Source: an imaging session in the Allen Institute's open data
# A picture that visual cortex registers and the mouse runs past

This mouse earns water by noticing when a flashing picture is replaced by another. She works at a gallop, and she reports a change by braking hard and then licking. For seven of her eight pictures she almost always does so. When the remaining one appears, she runs on as if nothing had happened.

Activity in her primary visual cortex (V1) identifies that picture without error. But the brisk extra burst with which V1 greets the other seven when they are new comes weakly and late for this one. The ignored picture also provides a natural experiment, because it changes the scene without stopping the animal. It suggests that much of what looks like adaptation in this cortex is an effect of stopping, which falls hardest on one band of deep cells.

## The circuit and the experiment

In the usual account, signals from the thalamus enter V1 mainly in layer 4, pass to the more selective cells of layers 2 and 3, and leave from there and from layer 5. Responses weaken when a stimulus repeats and strengthen when a mouse runs.

The animal was a six-month-old female at a late stage of training. Her neurons, excitatory and inhibitory alike, carried the calcium indicator jGCaMP8s, concentrated in their cell bodies. Two-photon imaging followed 3,526 cells at eight depths, from 46 to 321 µm, in one column of V1 400 µm wide. Each cell was sampled about every 105 ms. Activity is given as a percentage change in fluorescence.

I call the cells at 85–166 µm the upper cells; they presumably belong to layers 2 and 3. The cells at 244–282 µm form the deep band, probably mostly layer 4. Cell bodies are smallest and most crowded at 206–244 µm, larger at 282 µm and larger still at 321 µm, which may be the top of layer 5. These layer names are inferences from depth and appearance.

For an hour, a natural picture flashed for 250 ms, with 500 ms of grey between flashes. After an unpredictable number of repeats it changed, and a lick 150–750 ms later earned water. Five minutes of grey screen preceded and followed the task, and a 30-second film then played ten times. The mouse ran for 92% of the task, at a median disc speed of 58 cm/s. She reported 184 of 268 changes and licked at only 2 of 39 sham changes, although premature licks cut short 241 of her 553 trials.

## 1. The ignored picture is fully represented

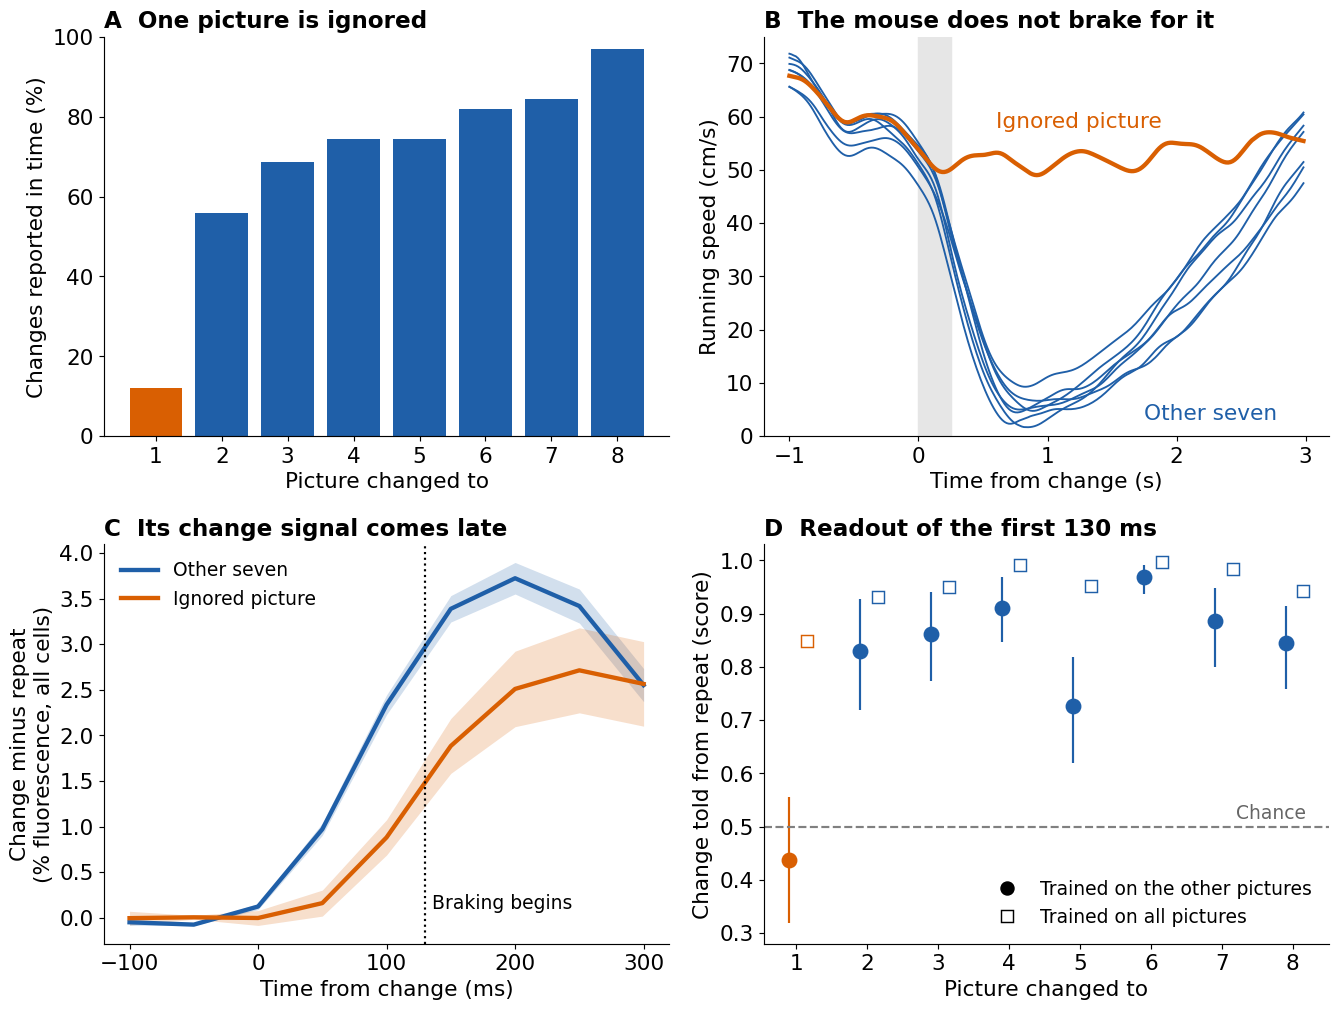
The mouse made two kinds of miss. With seven of the pictures she was mostly just late: 47 of her 55 misses were followed by a lick within 1.5 s. Speed seemed to be the obstacle. She succeeded on 93% of these changes when moving below 40 cm/s, and on 52% above 70 cm/s.

The remaining picture, numbered 1 in the figure, was different (panels A and B). She reported 4 of 33 changes to it, all four when she was already moving slowly. When running above 40 cm/s, she braked for none of 27 changes to this picture, against 160 of 176 changes to the others. The failure lasted the whole hour, and it had a direction: she reported 28 of 33 changes away from the same picture.

V1 was not blind to it. Its repeats excited 425 cells, the fewest of any picture but not far below the 457–806 excited by the others. A linear readout of the population, trained on repeats, named it on all 33 changes from the rise in activity over the first 130 ms. Information about which picture is present is therefore not enough to make this mouse act.

Other work has found that changes between two pictures are often easier in one direction, and that a network with depressing synapses partly reproduces this (Hu et al., 2021, PLoS Computational Biology). In such a network, detection depends on how strongly the new picture drives fresh synapses. This mouse may be an extreme case.

## 2. Its change signal is weak and late

Braking began about 130 ms after a change, so only earlier activity can have triggered it. In that early period, a new picture raised the average cell's fluorescence by 1.7 ± 0.1% more than a repeat of the same picture at the same running speed (mean ± standard error). For the ignored picture the excess was 0.3 ± 0.2%. Each of the other seven gave at least 1.0%. The deficit was clear in the upper cells and the deep band, and slight at 321 µm.

Its size depends on the measure. In spikes inferred from the calcium signal, the ignored picture's excess was about half the usual. When activity lingering from the previous flash was not subtracted, it was 1.1% against 1.7%, level with the weakest of the other pictures.

The other pictures shared a common signature of change (panel D). A readout trained on seven pictures could tell change from repeat for the one left out, scoring 0.73–0.97 on a scale where 0.5 is chance and 1 is perfect. For the ignored picture it scored 0.44. The signature did arrive, roughly 50 ms late (panel C). At 100–250 ms the excess reached about 60% of the usual size, and full size in the cells that responded to this picture; the score rose to 0.87.

An attractive guess is that a downstream circuit watches for a fast, general surge from V1 and applies the brakes when it comes. Two results limit that idea. First, a readout whose training included the ignored picture scored 0.85 on it even in the early period, so usable information was there. Second, the surge in this column did not govern single trials. On about 30 changes to other pictures, the early response was weaker than the ignored picture's median, yet the mouse braked on nearly all of them. Nor, at a given running speed, did its size predict when she licked (correlation −0.02).

The weakest surge thus belongs to the picture that fails, but this column does not set the decision alone. The case also rests on one picture in eight, and the best-reported picture had a below-average surge. The ignored picture might drive this part of V1 slowly because of its content; stray light from the screen suggests it was the darkest. Or its response might have faded because it rarely brings reward.

## 3. Adaptation is nearly complete after one flash

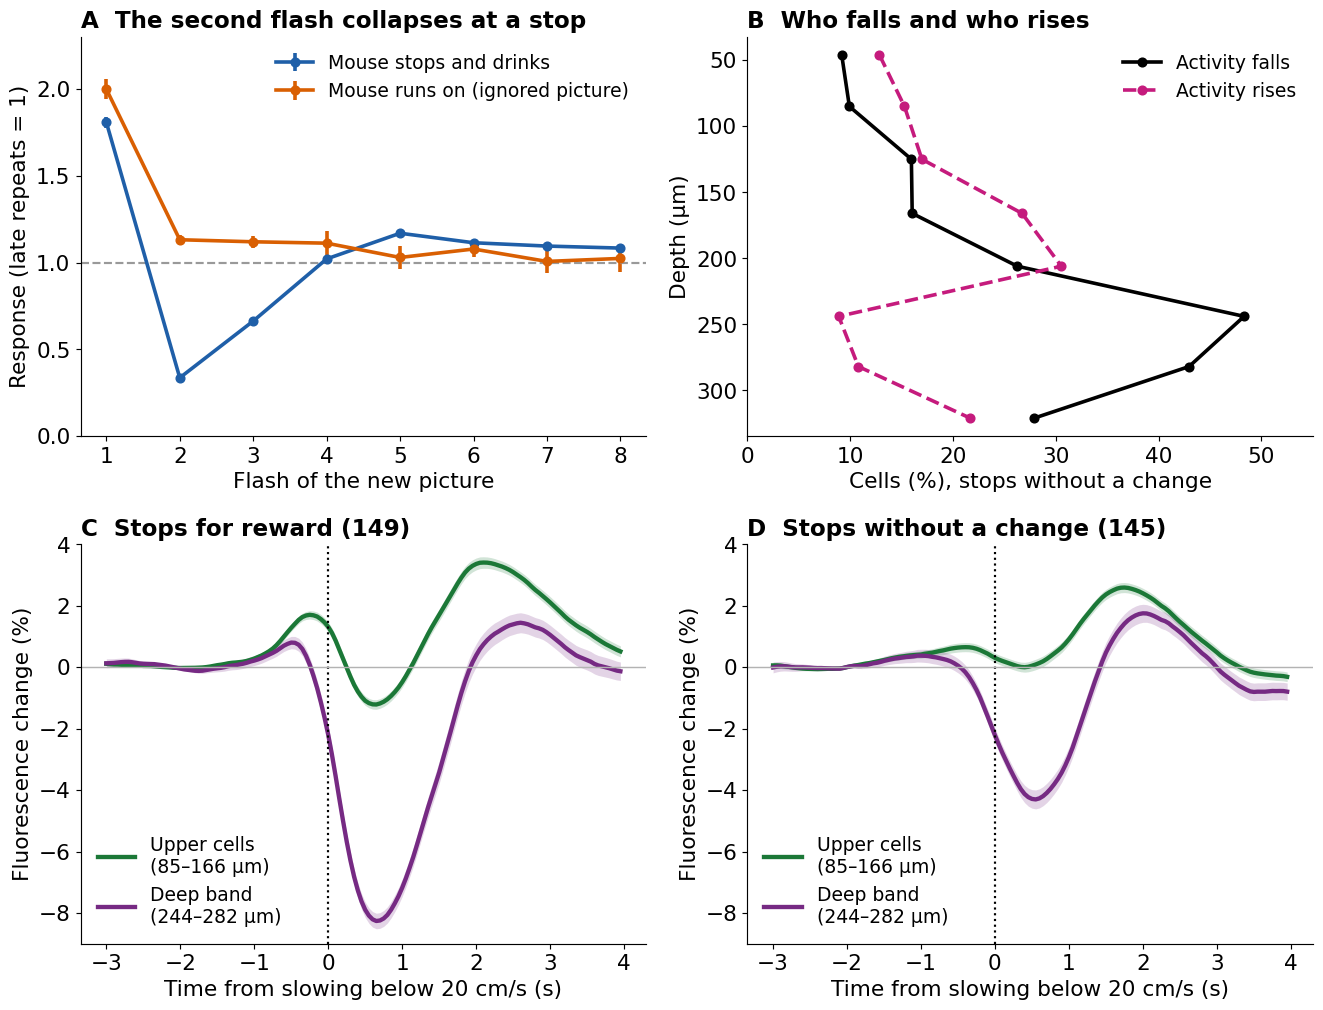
Cells that responded to a picture responded about twice as strongly to its first flash as to late repeats (roughly 1.5 to 2.4 times, depending on which cells are counted). On 25 changes when the mouse ran on past the ignored picture, the undisturbed course of this adaptation became visible (panel A). Relative to late repeats, the response was 2.0 on the first flash, 1.13 on the second and 1.12 on the third. For this picture at least, a single exposure did nearly all the work.

Earlier pictures left two further traces. A cell's response to a new picture was 17% smaller if the preceding picture had also excited it. And the first response was about 12% larger when a picture had been absent for three minutes than when it had been absent for about 20 seconds. Whether the previous change had earned water made no measurable difference.

Depression of recently used synapses, with a fast and a slow phase of recovery, would explain these effects, although the recording cannot locate them. Upper cells seemed to adapt more than the deep band, with first responses 2.4 and 1.7 times the repeat. That difference largely vanished when activity lingering between flashes was counted as part of the response, so it is not secure.

## 4. Stopping cuts visual responses and quiets the deep band

When the mouse stopped to drink, the response to the second flash fell to 0.34 of the late-repeat level. It recovered by the fourth flash, as she sped up again. Taken alone, this would look like very strong adaptation, but the comparison with 1.13 in the running mouse points to her behaviour instead.

The stop seems to matter more than the licking. Late repeats that arrived while she was nearly still evoked 0.53 of the usual response, and 0.52 on the 30 such flashes without nearby licks. Licking while still running left responses intact, at 1.11. The ignored picture's own responses also fell when she happened to stop, to 0.60.

Flash responses shrank in both the upper cells and the deep band, but overall activity divided sharply by depth (panels B to D). The mouse made 145 stops with no change and no reward, nearly all of them with licks. On these, 46% of deep-band cells became less active and 10% more active. Among upper cells, 14% fell and 20% rose. The deep band's mean fluorescence dropped by 4.0%, and by 7.6% on rewarded stops. The upper cells' mean barely moved at first, then rose about two seconds later as running resumed.

Part of this divide reflects how many cells the pictures drive. The few upper cells that responded to four or more pictures fell by 7%, as far as their many counterparts in the deep band (6%). Deep cells that responded to no picture fell by less than 1%.

The brain can shift when a mouse brakes, but such movement is unlikely to single out the visually driven cells. Cells at 125 and 244 µm were also imaged at the same instant, and on unrewarded stops they changed by 0.0% and −4.5%. The pattern held whether the glow of surrounding tissue was subtracted or left in.

Running is known to amplify responses in the visual thalamus (Aydın et al., 2018, Nature Communications). The deep band may therefore be losing thalamic drive at each stop. Consistent with a visual origin, nine stops in front of a blank screen produced no drop (+0.3 ± 1.1%). Those stops were few and gentler, however. No eye measurements were available, so changes in pupil, gaze or eyelid could contribute.

## 5. A thin middle band responds first and marks the picture's end

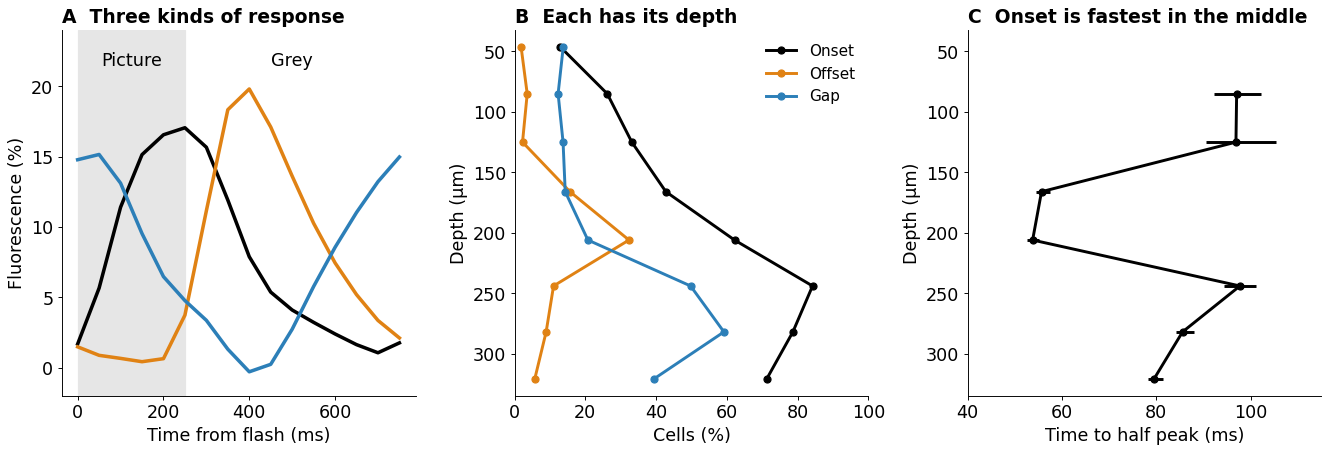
Cells responded at three moments of the flash cycle, and one cell could do so at more than one (panel A). Onset cells, 55% of the population, rose while a picture was on. Offset cells, 12%, rose just after it vanished. Gap cells, 29%, climbed through the later part of the grey interval. Stray light from the screen dipped during every picture, so the last two groups may partly be responding to brightening.

Onset cells grew commoner with depth, from 26% at 85 µm to 84% at 244 µm (panel B). They also grew less selective. Of those at 85 µm, 63% responded to only one picture, against 27% at 244 µm. A similar rise in responsiveness with depth is known for gratings (O'Herron et al., 2020, eNeuro).

The surprise is that the most responsive depth was not the fastest (panel C). The average onset response reached half its peak in about 55 ms at 166 and 206 µm, but took 78–98 ms at the other depths with enough cells to measure. This was not a clock error: the stray screen light marked the flash at the same moment in all eight planes.

The same thin band held most of the offset cells. They made up 32% of cells at 206 µm and 16% at 166 µm, against 2–4% above and 6–11% below. Cells here thus mark both the start and the end of a picture promptly.

My guess is that they receive a fast, transient thalamic input directly. The cells at 206 µm are nearly as small and crowded as those at 244 µm, so this band may straddle the base of layer 3 and the top of layer 4.

## 6. Deep cells build up a trace of the picture in the grey gap

Gap cells were concentrated lower down, making up 54% of the deep band and 13% of upper cells. Their activity fell when a picture appeared, reached its low point about 150 ms after the picture ended, and then climbed until the next flash.

A ramp of this shape is known in VIP inhibitory cells during this task, and was rare in excitatory cells of layers 2 and 3 (Garrett et al., 2020, eLife). Cell types were not identified here. But inhibitory cells are a small minority in cortex, so many of the deep gap cells must be excitatory.

The ramp depended on which picture was repeating. Nearly half of the gap cells, 47%, ramped after only one of the eight pictures. These cells reached 12% fluorescence by the end of that picture's gap, compared with 2% after other pictures and 6% during minutes of blank screen. They overshot their blank-screen level, so they were doing more than recovering from suppression.

A set of 263 gap cells from all depths, with no detectable onset or offset response, identified the picture on 98% of late repeats, 350–400 ms after it had disappeared. Their rise during the gap, which fading calcium would not produce, was by itself enough for 73%.

This trace took several flashes to form. At similar running speeds, the ramp climbed by about 5% after a picture's first flash and by 11–12% from the seventh onward. A readout of gap cells trained on late repeats named the picture only 32% of the time after the first flash, 63% after the second and about 90% by the fourth. Stopping was not the whole reason: when the mouse ran on past the ignored picture, the first gap still gave only 48%.

The simplest mechanism is a rebound, something like a neural afterimage that deepens with exposure, in which grey excites the cells that a picture has been suppressing. Such a trace could help compare a new picture with the one that has been repeating. Nothing here shows that the mouse uses it, and because no flashes were omitted, rebound cannot be separated from expectation.

## 7. A hundred cells name the picture, but a fast answer takes many more

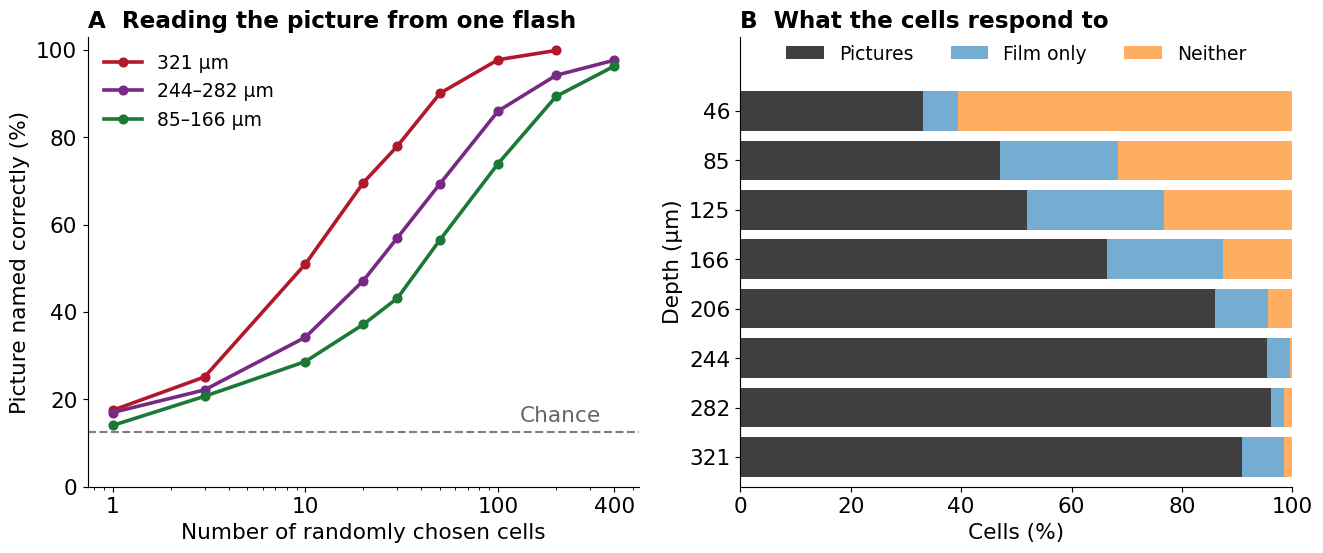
Given a whole flash, 100 randomly chosen cells identified the picture on 86% of held-out flashes, and 200 cells reached 95%. Shuffled labels gave 13%, which is chance. The information was spread very unevenly: eight cells, each selected as the best for one picture, also reached 95%.

Depth mattered (panel A). Fifty random cells scored 57% among the upper cells, 69% in the deep band and 90% at 321 µm. The largest share of responsive cells did not give the best code. The cells at 321 µm probably do better because they combine frequent responses with larger ones.

Running was also easy to read, with 100 random cells explaining 66% of the variance in speed. Reading anything in the 130 ms before braking was harder. In that time, 100 cells named the picture on only 52% of flashes. They detected a change with a score of 0.71 on the scale used above, and 1,000 cells scored 0.89. A circuit that must trigger a stop so quickly would probably need to pool widely, although electrical signals may require fewer cells than these slow calcium signals do.

## 8. Cells with no clear visual response lie near the surface

A quarter of the cells showed no clear response to any picture, but half of those responded reliably during the film. That left 443 cells, 13%, with no clear response to anything shown (panel B). They made up 61% of the sparse population at 46 µm, 22% of upper cells and under 1% of the deep band. Measurement noise was similar at all depths.

Most of them were demonstrably active: 86% produced clear calcium transients, and 20% became more active when the mouse stopped. Nor were they entirely blind. Pooled together, they identified the picture on 38% of flashes, three times chance. Many are probably narrowly tuned cells whose preferred stimulus never appeared, while others may mainly follow the animal's state.

The film may overstate visual responsiveness, for an odd reason. The mouse sprinted through it and halted at the same point, the end of the loop, on nine of ten showings, without licking. Some cells that seem to follow the film may be following her running.

## What this column suggests

In this one session, V1 kept an accurate record of the picture during the flash, whether or not the mouse acted on it. Over several repeats, gap cells built up a second record that bridged the grey interval. The picture she ignored stood out for a weak, late response to change. How strongly the cortex answered the next flash depended about as much on her running as on what she had just seen. Whether the delayed surge causes her blind spot, results from it or merely coincides with it would require following that picture through training.

